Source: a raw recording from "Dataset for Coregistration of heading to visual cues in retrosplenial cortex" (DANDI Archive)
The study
The authors ask how retrosplenial cortex aligns the sense of heading with visual landmarks. Awake mice are head-fixed under a two-photon microscope in an air-floated circular chamber with visual cues on its wall. A motor turns the chamber and the mouse walks along with the floor, so its heading relative to the cues changes while its head stays still.

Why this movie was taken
It is one of many recordings, collected across mice, cue sets and light or dark conditions. This one is a 'light fade' session in female mouse SKKS091 (TITL-GCaMP6s, Slc17a7-Cre); whether lights were on in this clip is not recorded. One grayscale panel shows GCaMP6s in cell bodies and neuropil of excitatory neurons, brighter when a neuron fires. The clip is 180 frames over 53.7 s, about 0.3 s apart, an excerpt of a longer recording. The chamber is still from 0 to 3.8 s, then turns at about 20 degrees/s to the end; starting heading is -110 degrees, and full turns are completed at 22.3 and 40.6 s. Pixels are 1.82 µm (field about 690 µm). Each frame averages 3 raw frames, binned 2x2 and lightly smoothed, with fixed contrast; motion and bleaching are uncorrected. The picture may be rotated or mirrored.

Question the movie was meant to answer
Does the fluorescence of individual cells or neuropil change with chamber rotation or the mouse's heading, and if so where and when?

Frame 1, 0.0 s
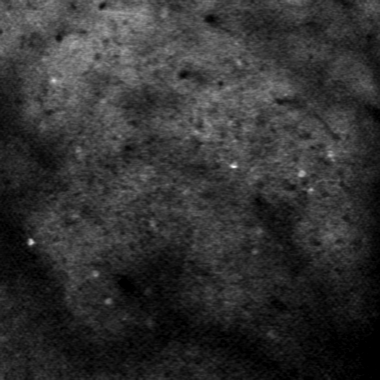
Excitatory neurons of mouse retrosplenial cortex lie in a dense neuropil of axons and dendrites, all filled with GCaMP6s. When a neuron spikes, calcium enters through voltage-gated channels and binds the sensor, which brightens within a few hundred milliseconds and fades over a second or more, so the signal is a delayed, smeared readout of firing. In other work, retrosplenial cortex receives head-direction input from the anterior thalamus and visual input from visual cortex, and some of its cells fire at particular headings or landmark views. Turning the chamber around the walking mouse will test whether cells here follow heading, rotation itself, or neither.

For now the chamber is still, with the mouse facing -110 degrees, so this frame is a stationary baseline. Most neurons are near resting calcium: the neuropil glows diffusely, and only about ten compact, roughly soma-sized spots stand out, several of them clustered on one side. These may be firing, but one frame cannot separate activity from strong sensor expression or chronically high calcium. Blood vessels exclude the sensor, leaving dark holes and a thin dark line that is probably a capillary; the broad dim bands are probably shadows of overlying vessels rather than silent tissue.

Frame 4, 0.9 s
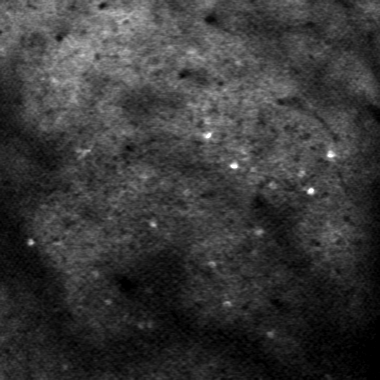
Several excitatory neurons fire while the chamber is still, so rotation is not needed to drive activity here. Two cells on the side with the bright cluster, and one nearer the middle of the field, brighten sharply by 0.3 s and stay bright. A fourth, close to the middle one, climbs more gradually to its peak at 0.9 s. Such rises over a few hundred milliseconds, sustained afterwards, fit spike bursts loading GCaMP6s with calcium. The staggered onsets suggest separate bursts rather than one synchronous event.

A few other somata brighten weakly, as does a small branched process, probably a dendrite. Meanwhile a neighbour in the bright cluster and a few cells elsewhere fade, as expected if calcium is being cleared after earlier firing. The capillary's outline also changes slightly, so a small focus shift could contribute to the weaker changes.

With heading constant, this activity could reflect tuning near -110 degrees, behaviour or spontaneous firing. At least some of the initial bright spots are now clearly active cells.

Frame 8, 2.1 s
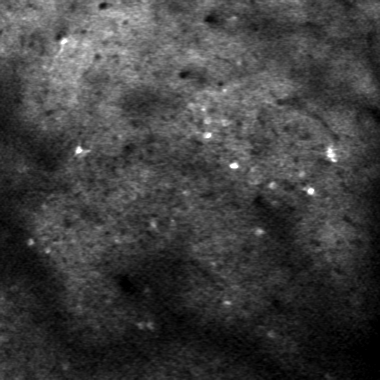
Activity grows across the field while the chamber is still motionless, so heading and rotation are not needed to raise it. The neuropil signal has climbed roughly 20% since 0 s, nearly evenly across the field, and the number of bright spots has about doubled. A shared rise like this fits growing input or arousal, although the clip carries no running or pupil record to show it.

A fresh set of neurons fires within this rise. The branched structure noted earlier stays dim until 1.5 s, then flares by 1.8 s and is brighter still at 2.1 s. It shows a compact, soma-sized body with short arms, so it is probably a cell body with its proximal dendrites. A second cell, beside a vessel far from the first, lights up over the same two frames along with a thin process, probably a dendrite. Next to the capillary, the bright spot gains an active neighbour from 1.8 s. Just beyond the sustained middle cell, several small spots brighten together at 1.5 s, which suggests shared input.

The two middle cells and one in the bright cluster stay high, implying continued firing, while the cell at the far edge dims as calcium clears.

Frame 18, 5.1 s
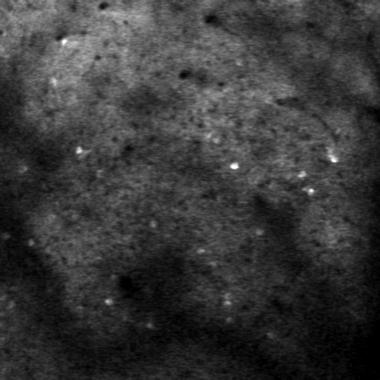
Neuropil across the whole field brightens abruptly as the chamber starts turning at 3.8 s. Its signal jumps about 15% within one frame by 3.9 s, then sinks below the pre-rotation level by 5.4 s, as expected if many axons and dendrites receive a brief shared input and then fall quiet. Visual motion, the start of walking or arousal could each cause this. The head stays still, so vestibular input, which dominates angular-velocity signals in mouse retrosplenial cortex (PMC8823706), should contribute little.

Individual neurons respond unevenly. A cell next to the capillary flares at 4.2 s, and a cell close beside the upper middle one, silent until 3.6 s, flares at 3.9–4.2 s while the upper middle cell declines. Faint somata at one edge are bright by then too, though their rise began before the turn. By 4.8 s a member of the bright cluster brightens, and its neighbour, active since 0.3 s, begins to fade. The branched cell weakens slowly, consistent with calcium clearing, while the lower middle cell stays bright throughout, so a heading change of roughly 25 degrees has not silenced it.

Vessels scarcely move at onset, so a focal shift explains little of this.

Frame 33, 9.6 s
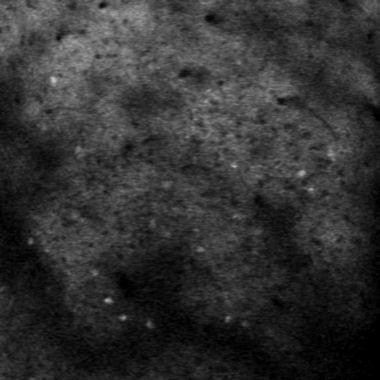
Activity passes from one set of excitatory neurons to another as the mouse turns through roughly 90 more degrees, while the neuropil shows no comparable surge. The lower middle cell, high since 0.3 s, stays bright to 6.0 s, then dims in steps and is nearly lost by 9.0 s. Two members of the bright cluster also fade, one by 6.6 s and the capillary-side one more gradually, while their neighbour stays active with fluctuations.

Other neurons take over in turn: one below mid-field peaks around 6.0–6.6 s, and another nearer the lower vessel flares at 7.2 s, stays bright to 9.0 s and then fades. A group beside that vessel persists and gains members.

Such staggered bursts would fit cells tuned to different headings, but a single pass cannot exclude time or behaviour. Heading-tuned cells should recur about 18 s later. Movement softens the tissue at 6.6 s, yet these longer changes outlast it.

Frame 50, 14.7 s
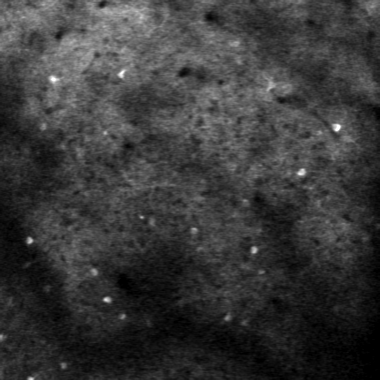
Two neurons that fired while the chamber was still become active again, then hand over to a different group, during about 100 more degrees of turning. The cluster cell and the lower middle cell active from 0.3 s, roughly 150 µm apart, both flare by 9.9–10.5 s, as does another cell further down. The middle cell fades from 11.4 s, as expected for calcium clearance. The cluster cell drops from bright at 12.0 s to nearly lost at 12.9 s, fast for GCaMP6s, and the capillary blurs then, so a focal shift probably contributes. Both fired at -110 degrees and now near +10 degrees, so neither has a single narrow heading field.

A second group lights up from about 13 s. The other cluster cell, which brightened after the turn began and had faded by 11.4 s, returns at 13.2 s together with a cell beside the lower vessel. A cell at the far side and one at the capillary's end join by 13.8 s, and two branched neurons appear by 14.7 s. These cells stay bright after the capillary sharpens, so the wave is not simply a change of plane, though it begins just as the plane recovers.

The neuropil rises only a few percent.

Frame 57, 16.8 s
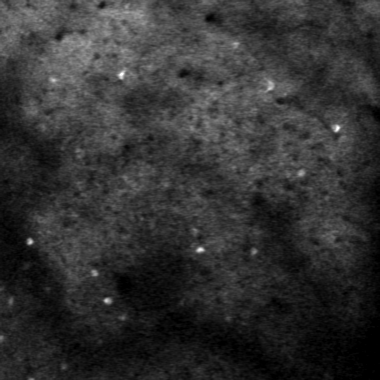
At least ten excitatory neurons are now active together, the fullest expression of the group that began to fire near 13 s, while the cluster and middle cells that fired earlier are silent. Around 15.0–15.6 s the capillary-end cell, two branched neurons near vessels, cells by the lower vessel and several others reach their peaks within about half a second of each other, so shared input or overlapping tuning is more likely than a simple relay from cell to cell. The capillary is still traceable, and the vessels hold their positions.

The branched neurons peak at 15.0–15.3 s and then lose only about a quarter to a third of their signal by 16.8 s, the slow fall expected as calcium clears or firing wanes. A cell below mid-field is barely visible at 15.6 s yet bright at 16.2 s, while its nearest neighbour dims, which makes a field-wide refocus an unlikely cause. It is the cell that flared at 7.2–9.0 s, now firing about 170 degrees further round the turn, so it too lacks a single narrow heading field.

Several other somata fade gradually. The capillary-end cell and two near the lower vessel largely persist. No heading passed since rotation began has yet been revisited.

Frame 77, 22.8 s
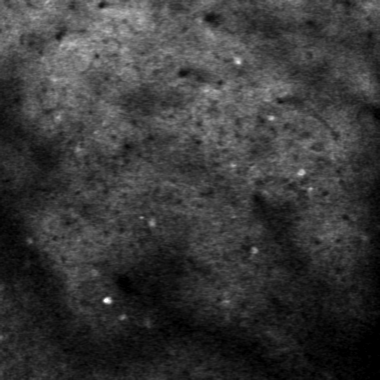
The active ensemble switches back as the mouse completes its first full turn at 22.3 s. The branched neurons, the capillary-end cell and others of the previous group decay through 17–19 s. At 18.0–18.6 s the cluster cell and the central cell flare together, roughly 150 µm apart. They are the same two that fired from 0.3 s and again at 10–12 s, so this is their third joint bout, and it starts about 8.4 s, or 165 degrees, after the second. Their shared timing fits common input or similar tuning, with activity at nearly opposite headings. They stay bright to about 21 s and then fall.

At 21.9–22.2 s the brain moves, more strongly than at any earlier moment, by about 8 µm sideways and probably also in depth. A central cell that had been moderately bright jumps to its peak in those frames and drops straight back, as it also did during the 12.9 s movement, so that peak is mainly optical. The two joint cells were already declining and stay dim once focus returns, so their firing had probably ended.

As the plane recovers, the lower-vessel cell and the other cluster cell become bright by 22.5–22.8 s, about half a turn after their bout at 13.2 s. Heading is only now starting to repeat.

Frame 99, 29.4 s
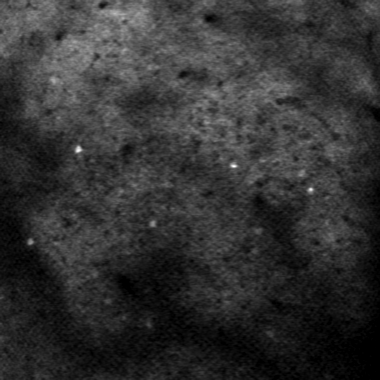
The two ensembles change places again as the mouse revisits headings passed between about 4.5 and 11 s. The capillary-end cell flares by 23.4 s and fades by 28 s. Its two bouts so far began about 185 degrees apart, so it lacks a single heading field. The lower-vessel cell, bright at 22.8 s, is nearly lost by 26.1 s, and the cluster cell that rose with it also fades.

Three neurons then build in turn: the other cluster cell by 24.9 s, the branched far-side cell first seen at 1.8 s by 26.1 s, and the central one by 27.3 s. All stay visible to 29.4 s, implying sustained firing. The cluster and central cells are now in their fourth joint bout. The cluster cell brightens as its immediate neighbour fades, which a focal shift would not easily explain. Small spots and nearby neuropil brighten at 27.3 s and largely subside by 28.2 s, perhaps from brief local input.

The cell that flared at 7.2–9.0 s shows only a faint version near 24 s and none at the matching 25.5–27.3 s, so heading alone does not set its firing. Alternation roughly every half turn instead suggests cells that respond at two opposite headings, as described in retrosplenial cortex (PMC6055052), or a behaviour recurring at that interval.

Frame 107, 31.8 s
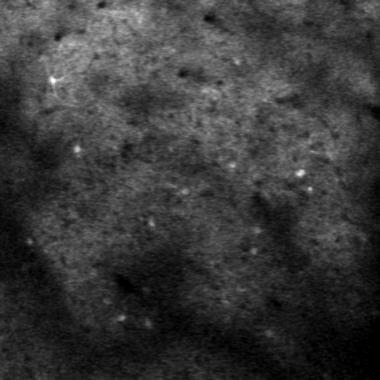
Firing changes little to 30.9 s, then the brain moves, so part of the apparent handover that follows is not a change in activity. The far-side, central and cluster neurons stay bright, implying sustained firing or slow clearance across about 30 degrees of heading. A cell lower in the field brightens modestly by 30.6 s while the capillary is still sharp, so that gain is probably real.

At 31.5 s the capillary vanishes and all three sustained cells dim or disappear together, while a mid-field cell jumps and then falls back by 31.8 s, too fast for GCaMP6s clearance. The same mid-field cell jumped in the 12.9 and 22.2 s movements, so a shift in depth explains this best. The far-side cell recovers by 31.8 s. The branched neuron first seen at 12.9 s, now with dendrites visible, and the second cluster cell become bright as the plane returns, and firing and refocusing cannot yet be separated.

The movements at 12.9, 22.2 and 31.5 s are about 9.3 s, or half a turn, apart. Something in the mouse's gait or the chamber therefore repeats at opposite headings, and each time the same cluster cell comes on just afterwards. Movement or the behaviour behind it could mimic tuning.

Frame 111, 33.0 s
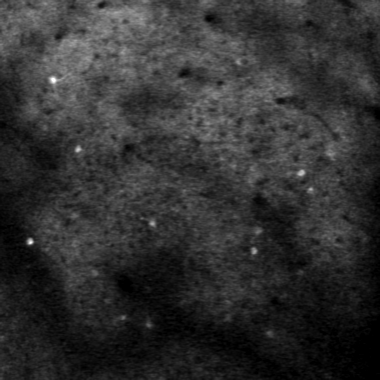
Focus recovers, which helps separate firing from movement: several excitatory neurons remain bright once the capillary is sharp again by 32.4 s. The branched neuron's soma stays bright to 33.0 s, so its signal was not just a product of the depth shift. Its dendrites fade while the soma persists, either because they leave the focal plane or because calcium clears faster from thin processes. Both cluster cells are visible, the one that returned at 31.8 s the brighter.

A neuron at the far edge had been moderately bright since about 25 s and vanished with the movement. It returns at 31.8–32.1 s and by 32.4 s is about twice as bright as before, so it is probably firing more strongly and not merely coming back into view. Two mid-field cells instead vanish by 32.4 s, probably mainly through refocusing.

The heading matches about 13.5–14.7 s of the first turn, when the same branched neuron, the same cluster cell and the far-edge cell were also active or becoming so. All three are candidates for heading tuning. However, the branched and cluster cells were also active near 23–25 s, close to the opposite heading, so they would need two preferred headings, and movement preceded each of these bouts.

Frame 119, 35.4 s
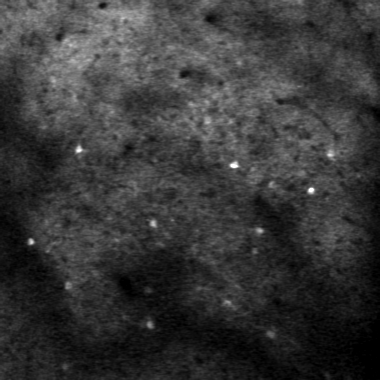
The ensembles exchange once more as the mouse turns through nearly 50 more degrees. In the bright cluster, the neuron that returned after the movement fades from 33.3 s and is almost gone by 35.4 s, while the cell about 35 µm away brightens steadily to 34.2 s and stays high. The central neuron, faint at 33.3–33.9 s, jumps at 34.2 s, joining this cluster cell as in its earlier bouts. A small cell just beyond the capillary's end, active at the start of the movie, also strengthens. A pair below mid-field diverges too, one gaining as the other fades. Such opposite changes, with the capillary still visible, point to separate firing, though a small focal shift could sharpen the step at 34.2 s. The branched neuron's soma dims to less than half by 35.1 s, as expected for calcium clearance.

These headings match about 14.7–17.1 s. The branched neuron declined there too. The cluster exchange, however, came later in the first turn, near 18 s and about 50 degrees further on, and it also occurred near 10 and 25 s. The exchanging lower pair is a different pair of cells from the one at 15.6–16.2 s. So the alternation repeats without being tightly fixed to one heading.

The neuropil shows no comparable surge.

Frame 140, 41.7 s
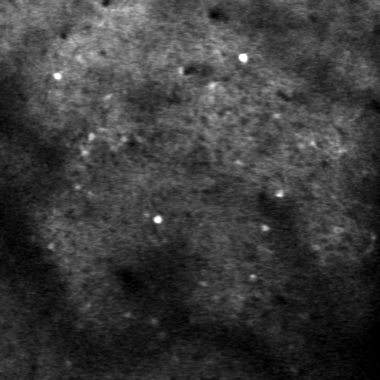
Firing hands over again as the second turn finishes at 40.6 s, then the brain moves and the field begins to brighten. With the capillary still sharp, the neuron at the far side fades by 38.4 s, and one at the far edge dims by 39.6 s as a close neighbour appears. The central neuron stays bright to 40.8 s, implying continued firing across more than 100 degrees. Small spots in the neuropil near it brighten at 37.5 s and soon subside, as expected for brief local input.

The cell just beyond the capillary's end flares at 37.5–38.4 s and fades again. It lies nearly 50 µm from the cell that flared near 24 s. It was weakly active at the matching headings near 19–20 s, so some heading dependence is possible.

An upper neuron, faint at 39.6 s, is bright by 40.8 s, before the movement. It had brightened briefly at 22.2–23.1 s at almost the same heading, which makes it a candidate for tuning. By 41.7 s the vessels have shifted and the capillary has vanished, so jumps in two other cells may be optical. Yet the neuropil is already more than 10% above its level at 40.8 s and many faint somata are appearing, which earlier movements did not produce.

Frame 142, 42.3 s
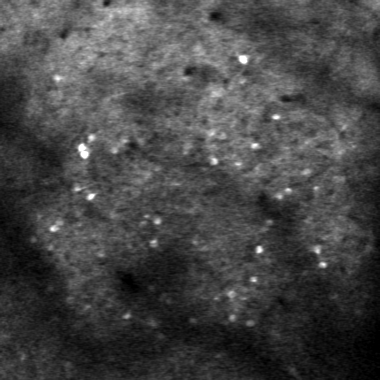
A burst of activity is spreading through the network, on top of the movement. The neuropil signal climbs to about 30% above its level before the movement, in every part of the field, and the number of bright spots rises from about 20 at 41.1 s to nearly 60. Refocusing alone would exchange one set of structures for another; it would not be expected to brighten the whole neuropil. Arousal or a bout of movement by the mouse could recruit cells in this way, though the clip records neither.

The plane does move in the same step. Two well-separated cells that had jumped with the movement drop within one 0.3 s frame, too fast for GCaMP6s clearance, while vessel outlines change and part of the capillary returns. Tissue features only partly match those seen before the movement, so some new cells may simply lie at a slightly different depth.

Two adjacent neurons at the far side and a third beside them become bright, the three together forming a new group. A cell below them strengthens at 42.0 s, before the plane returns, and stays bright. The upper neuron that fired before the movement remains bright, consistent with sustained firing. The central and cluster cells that had been active stay dim, so their bout has probably ended.

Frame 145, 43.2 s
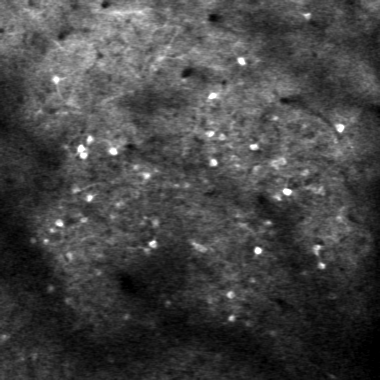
The population burst reaches its height: nearly 90 spots are bright by 43.2 s, about four times the usual number, and the neuropil peaks near 42.6 s at about a third above its earlier level. The neuropil and capillary pattern has been almost steady since 42.3 s, so a moving focal plane cannot account for this growth. Many of the cells had never been visible before. They climb frame by frame, reaching half their peak at different times between about 41.7 and 43.5 s, as GCaMP6s loading after staggered spike bursts would produce. A small lasting offset in depth may still have brought some of them into view.

The cell beside the far-side pair is faint at 42.3 s, strengthens at each step and is very bright by 43.2 s. An upper mid-field cell follows a similar course. Fine processes stand out too, fitting calcium in dendrites or axons. Only a few cells fade, among them the one beside the capillary.

The capillary-end cell brightens from 42.6 s, near the heading of its second bout at 23 s. The far-side branched neuron and the second cluster cell are up as well, about half a turn after their last bout, so the recurring ensemble is included in the burst. Most of the recruited cells, however, were silent at this heading on the previous turn.

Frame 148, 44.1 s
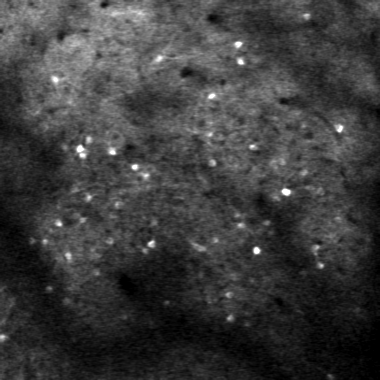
The population burst starts to subside, although a few excitatory neurons join late, during about 20 degrees of further turning. The neuropil signal falls by roughly 10%, and the number of bright spots drops from nearly 90 to about 60, while the focal plane stays almost constant. A decline spread over about a second fits calcium clearing as shared drive ends.

Three neurons rise against this trend. One close beside the already active upper cell is weak at 43.2 s and bright from 43.8 s while its neighbour changes little, so a spike burst explains it better than refocusing. Near the far-side group, a soma strengthens at each step to 44.1 s, the gradual climb expected as bursts load GCaMP6s, while the cell touching it dims slightly. A third neuron, near an upper vessel, brightens at 43.5 s together with one thin process, probably a dendrite. The process fades before the soma, as faster calcium clearance from a thin branch would produce, although it may also leave the focal plane.

Two mid-field cells that flared with the burst weaken, and one becomes a pale disc, consistent with calcium clearing. The far-side group and the capillary-end cell stay bright.

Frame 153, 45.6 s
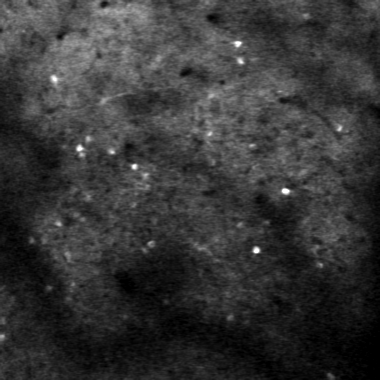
The population burst dies away over about 30 degrees of turning. The bright spots fall from about 60 to 40, and the neuropil returns to within a few percent of its earlier level. Loss over one to two seconds, spread across the field while the plane changes only slightly, fits calcium clearing after a shared burst. The neuron near the upper vessel is nearly gone by 45.0 s, as is an upper mid-field cell, and several somata around the far-side group and below mid-field fade together.

A smaller set stays bright: the upper pair, one far-side cell, the soma beside that group and two neurons on the capillary side of the field below the cluster. Their bursts outlast the common decline, so they are probably still firing. One of these last two also fired at about 14.7–15.6 and 23–25 s.

A thin branched process, probably a dendrite, emerges beside the vessel shadow at 44.7 s and is clearest by 45.3 s. With no bright soma attached, it could be dendritic calcium or simply a process entering focus.

The heading matches that of the 7.2–9.0 s flare, but a bright oblique process now crosses that cell's position, so whether it repeats cannot be judged.

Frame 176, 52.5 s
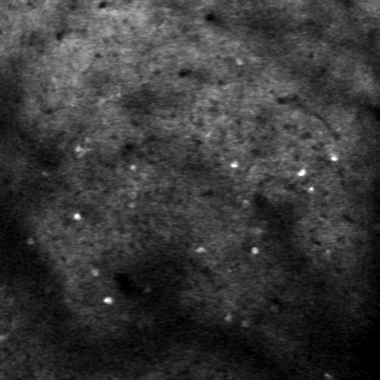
The alternation of ensembles resumes over roughly 135 degrees of turning, with the capillary visible throughout. The mid-field cell above the central one peaks near 48 s, holds to about 50 s, then fades. By 49.2 s the central neuron and the cluster cell that has fired with it since the start are bright again, after several silent seconds through the population burst. Two touching cells beyond the capillary's end, both active in the first seconds, are bright by 49.5 s, and one has dimmed by 52.5 s.

From 51.6 s the other group returns. The second cluster cell brightens, the cell by the lower vessel flares at 52.2 s, and others follow by 52.5 s. These are the same two cells that came on at 13.2 and 22.5 s, and the cluster one also at 31.8 and 42.3 s. This time the tissue is steady, so their return is not an optical effect of movement. Their onset headings, near 75, -100, 80, -70 and now 115–120 degrees, fall on two opposite sides of the chamber, with some drift. That pattern suits a preference for two opposite headings, or behaviour that repeats each half turn.

With movement absent at the matching heading near 50 s, heading does not dictate movement every time. The neuropil shows no surge.

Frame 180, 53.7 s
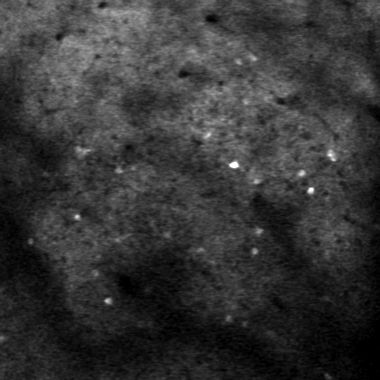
The ensembles change places once more over the last 24 degrees or so of turning. In the bright cluster, the neuron that rose at 51.6 s dims from about 53.1 s while the cell beside it brightens by 53.4 s. The central neuron dips and then climbs from 53.1 s to its brightest at 53.7 s, in step with that cluster cell, as added spikes load more calcium. Below mid-field, one of a pair fades as its partner appears. A cell joins the one at the capillary's end at 53.4 s, another near the upper vessel appears then, and one beyond the central neuron follows at 53.7 s.

Vessel outlines shift only slightly, and opposite changes in neighbours favour separate firing. The heading matches 34.2–35.4 s, when the same cluster cells and the same lower pair made similar exchanges, which supports heading tuning in a subset. But this cluster handover has also occurred near 10 and 25 s, on the opposite side of the chamber, so these cells do not mark one heading. Recurring behaviour remains possible. The neuropil shows no comparable surge.

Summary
Excitatory retrosplenial neurons combine head-direction and visual inputs (known from other work), and GCaMP6s reports their spikes as calcium signals that rise within a few hundred milliseconds and decay more slowly. Activity was already growing while the chamber was still: the neuropil signal rose roughly 20% and bright spots about doubled by 2.1 s. At rotation onset the neuropil jumped another 15% by 3.9 s, then fell below its pre-rotation level by 5.4 s.

During rotation two sets of neurons alternated. One, including a central and a cluster cell about 150 µm apart, was active at 0.3–6, 10–12, 18–21, 25–31, 34–40 and 49–53.7 s. The other, including the neighbouring cluster cell, peaked near 15, 24, 32, 43 and 52 s. The tissue moved at about 12.9, 22.2, 31.5 and 41.7 s, roughly every half turn. From 41.7 s a burst spread through the field. Bright spots rose from about 20 to nearly 90 by 43.2 s, the neuropil rose about a third, and both subsided over the next several seconds.

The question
Yes, both cells and neuropil change. The neuropil brightens field-wide at rotation onset and at 42–44 s, with smaller local gains at 27.3 and 37.5 s. Cells change with time, and some do so with heading, but mostly not at one heading each. Between the two full turns, activity patterns of cells visible before 41 s resemble each other most at delays near half a turn (8.4–9 s, correlation about 0.19) and more weakly near a full turn (about 0.13). One cluster cell switched on near -94 and 72 degrees on the first turn, -103 and 79 on the second, and -73 and 114 on the third. Such two-sided preference resembles the bidirectional cells described in rat retrosplenial cortex (PMC6055052).

Against heading alone, activity grew at constant heading, the 7.2–9.0 s flare did not return at the matching time on the second turn, exchange headings drifted by tens of degrees, and movement recurred at the same half-turn interval. The last return, at 51.6 s, came without movement, so it is not optical. With constant speed and only two full turns, heading, elapsed time and repeated behaviour cannot be separated. Lighting is unknown, so landmark control cannot be assessed.

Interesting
1. The 42–44 s burst is probably real population firing. Cells kept rising frame by frame after the focal plane had largely steadied, the whole neuropil brightened, and earlier movements did nothing similar. A second recording from this mouse shows a similar movement followed by many bright cells, at a different heading, which points to behaviour or arousal. Confidence is moderate, because the tissue never returned fully to its earlier depth. Running and pupil recordings, plus volumetric imaging or a calcium-independent red marker, would test it.

2. Neighbouring cluster cells about 35 µm apart alternate repeatedly (exchanges at 9.9, 13.2, 18.0, 24.9, 33.6 and 53.4 s, and near the movements). They may prefer different pairs of opposite headings, or compete through local inhibition. Confidence is high that they fire separately, low for mechanism. Motion-corrected tuning curves over many turns, at several speeds and in both directions, would separate heading from a fixed rhythm; perturbing interneurons would test inhibition.

3. Neuropil brightens at the start of rotation although the head does not move, so visual motion or the mouse's walking, more than vestibular input, is the likely source. Other recordings from this dataset vary: one shows a similar rise, others a weak, delayed or absent one. Confidence in the cause is low. Comparing light with dark, and walking with still onsets, would separate them.

